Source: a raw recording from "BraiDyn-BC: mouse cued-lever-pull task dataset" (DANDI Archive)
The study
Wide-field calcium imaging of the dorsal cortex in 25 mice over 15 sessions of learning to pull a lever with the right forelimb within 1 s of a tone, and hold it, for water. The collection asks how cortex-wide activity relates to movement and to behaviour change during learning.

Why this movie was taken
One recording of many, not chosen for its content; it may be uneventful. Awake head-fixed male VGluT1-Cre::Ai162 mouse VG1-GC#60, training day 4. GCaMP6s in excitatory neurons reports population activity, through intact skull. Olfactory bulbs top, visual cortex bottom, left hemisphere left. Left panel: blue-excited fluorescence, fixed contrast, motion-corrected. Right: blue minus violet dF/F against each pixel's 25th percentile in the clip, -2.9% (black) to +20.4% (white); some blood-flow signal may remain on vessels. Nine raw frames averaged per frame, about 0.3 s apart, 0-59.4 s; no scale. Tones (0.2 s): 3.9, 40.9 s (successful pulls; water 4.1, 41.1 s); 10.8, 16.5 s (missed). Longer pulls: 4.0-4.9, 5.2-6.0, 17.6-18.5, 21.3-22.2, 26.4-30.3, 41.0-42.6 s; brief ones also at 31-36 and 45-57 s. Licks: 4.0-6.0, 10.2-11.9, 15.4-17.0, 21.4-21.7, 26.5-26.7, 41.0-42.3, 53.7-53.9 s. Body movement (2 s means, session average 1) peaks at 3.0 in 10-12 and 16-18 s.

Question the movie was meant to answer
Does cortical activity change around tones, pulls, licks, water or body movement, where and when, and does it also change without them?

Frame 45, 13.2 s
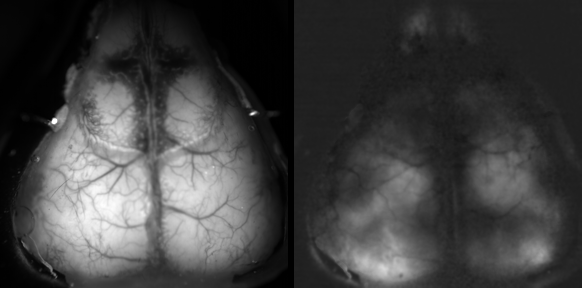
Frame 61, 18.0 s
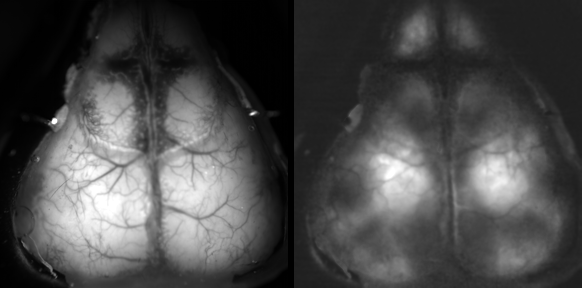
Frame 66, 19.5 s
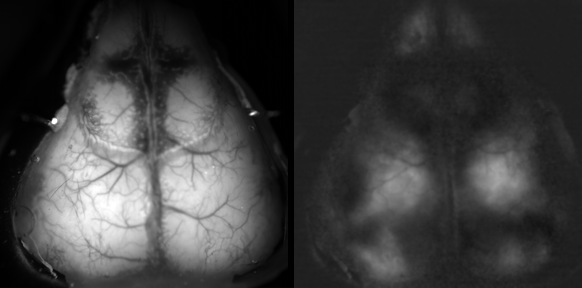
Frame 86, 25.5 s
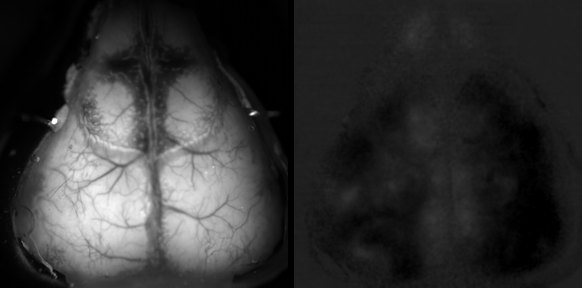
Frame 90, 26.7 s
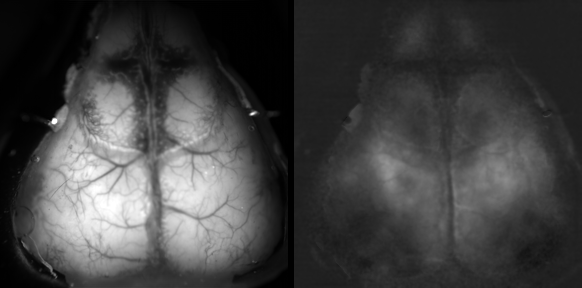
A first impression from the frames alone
A small mirror-placed somatosensory domain falls silent on its own, one hemisphere at a time. Seen: the right patch has a small low spot at 13.2-13.5 s that becomes a sharp oblique hole at 15.0 s, and a low recurs nearby at 37.2-40.5 s. On the left a low spot lies at about the mirror position at 26.7, 30.3, 33.9, 35.4-36.0, 55.2 and 57.6 s, sometimes while the surrounding patch is active. At 35.4-36.0 s the left is low without an equal right low, and at 15.0 s the reverse. The notes treat these as separate local lulls; the shared position suggests one body-part territory. Inference: excitatory neurons serving one limb or trunk segment may lose input, for example when a limb is unloaded, or be actively inhibited by neighbours. Wide-field holes this compact are not explained by a global blood-volume fall. A raised per-pixel baseline or an underlying vessel remains possible.

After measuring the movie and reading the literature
Mirror-placed touch-cortex dips, partly a blood-flow effect
Small dark spots do recur at mirror-matched places in this mouse's touch cortex, but most left-side ones are deepened by the blood-flow correction, and the clearest right-side one is a small patch whose signal fell further than its surroundings after a large activation.

What could not be tested comes first: the raw violet channel, a calibrated correction, hindlimb video and a limb map are missing, so neither the cause nor the body part is established. Everything below concerns three movies of one mouse, with a crude look at three others.

The dark spots are there. The left low recurs within a few pixels and the right one near its mirror position, each 12-27 px across and about 2 % deep. One set of listed right lows, at 37-39 s, lies about 15 px further back and should not be pooled. With a threshold of -1 % there are 7 left and 3 right events.

The two sides differ. Only 2 of 7 left events, but 2 of 3 right, exceed -1 % in blue alone. On the left, violet often carries the effect: at 58.5 s blue is +0.31 % and violet +2.0 %. The site is a violet hot spot with vessel-shaped signal. With an assumed 0.6 gain, 3 of 7 left and 2 of 3 right events remain, so part may be neural. Subtracting violet at unit gain could have made the other left lows; the 25th-percentile baseline sets their absolute level, and black clipping hides depth at 57-59 s. Averaging nine frames would not create holes.

'Falls silent' is too strong. At 33.9-36.0 s the left core stays at baseline as neighbours rise. At 14.1-16.2 s the right core and its surround are both coming down from a large activation, and the core falls further, to -2.0 %. That is a real local difference in blue fluorescence, but such levels occur at other times too.

'On its own' and 'one hemisphere at a time' are also unproven. Six of seven left events touch a lever pull, yet about four would by chance (p 0.11); an onset test was suggestive (p 0.022; 0.066 in blue) and reversed sign on day 1. Left and right lows coincide at chance rate, and one right event is bilateral.

The sites are not clearly special. Dips of -1.83 % or lower occur at 8 % of random sites, and blue dips as deep as the right one at 32 %. Recurrence stands out in this movie (top 4-7 %) but not on day 1 or at rest. Day 1 gave three short events and rest none; no other mouse gave a convincing pair.

The passages read of the source paper do not report this. The nearest paper opened, PMC10097678, treats limb territories as separate. What is left as new is four blue-supported lows in one movie: a modest lead.

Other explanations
A. Haemodynamic over-correction alone. For: left r with violet -0.66; 5 of 7 left events lack blue contrast below -1 %. Against: 4 of 10 events are in blue. About 20 % as sole cause; about 60 % as the main cause on the left.
B. Ordinary patchiness: any S1 spot shows such lows at times. For: control and grid results. Against: both sites are in the top 4-7 % for recurrence in this movie. About 35 %; compatible with the best explanation.
C. Active inhibition by neighbours. For: left core flat while surround rises. Against: lack of drive predicts the same; at 15 s the surround is near baseline. About 7 %, not separable here.
D. Unloaded limb. No limb-resolved signal. Cannot tell, about 15 %.
E. Truly spontaneous. Untestable without video. 6 of 7 left events touch a lever pull, but 4.15 are expected by chance (p 0.11) and right events do not (1 of 3, p 0.95). The onset-averaged test gave left -0.33 %, p 0.022 corrected but 0.066 in blue, right +0.32 %, and day 1 reversed in sign (+0.11, -0.13 %). A pull link is therefore unproven, and so is its absence. Right 14.1-16.2 s overlaps licks from 15.4 s but starts before them.
F. Baseline choice. It sets absolute level, so 'below baseline' is weak; spatial contrast of the strongest lows stays negative under four baselines (35.4 s left -0.96 to -1.95; 15.0 s right -1.4 to -2.7).
G. Saturation or glints: no saturation; glints near the right site are smaller than the hole. About 5 %.

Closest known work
Nearest opened: PMC10097678 (passages): in behaving mice, forelimb and hindlimb S1 treated as separate areas, with wide-field maps of forelimb displacement. Same: limb territories behave separately. Differs: imposed movement; no spontaneous compact low in the passages read.
PMC3400596 (opened, passages): paw-evoked voltage-dye foci in anaesthetised rats. Same: limb-specific foci. Differs: evoked activation; no compact low in the passages read.
PMC12307678 (opened, passages): same data, no sub-regional lows reported.
PMC6814845, PMC12221400, PMC4909937: seen in search only, no claim rests on them.
Left as new: at most 4 blue-supported lows at two near mirror-matched sites in one movie of one mouse. Blood-flow contamination of wide-field GCaMP is established knowledge; my searches did not return the dedicated methods papers.

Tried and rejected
Four baselines: strongest contrasts stay. Saturation: negligible. Pull locking: event test p 0.11 left, onset test p 0.022 corrected and 0.066 blue, sign reversed on day 1. Strict alternation: joint frames equal chance. Bilateral network: left seed r 0.15 at the mirror, right seed 0.39 (up to 0.60 nearby) here; 0.29-0.54 at the mirror on day 1 and rest, but only 0.04-0.26 there in blue and -0.16 and 0.07 in this movie's blue. Fitted violet gain: negative slopes here, unusable. Control-site rarity: depth not unusual; recurrence unusual only in this movie. Withdrawn from my first draft: that only the right core at 15 s truly falls below baseline, and that left dips are tied to pulls.

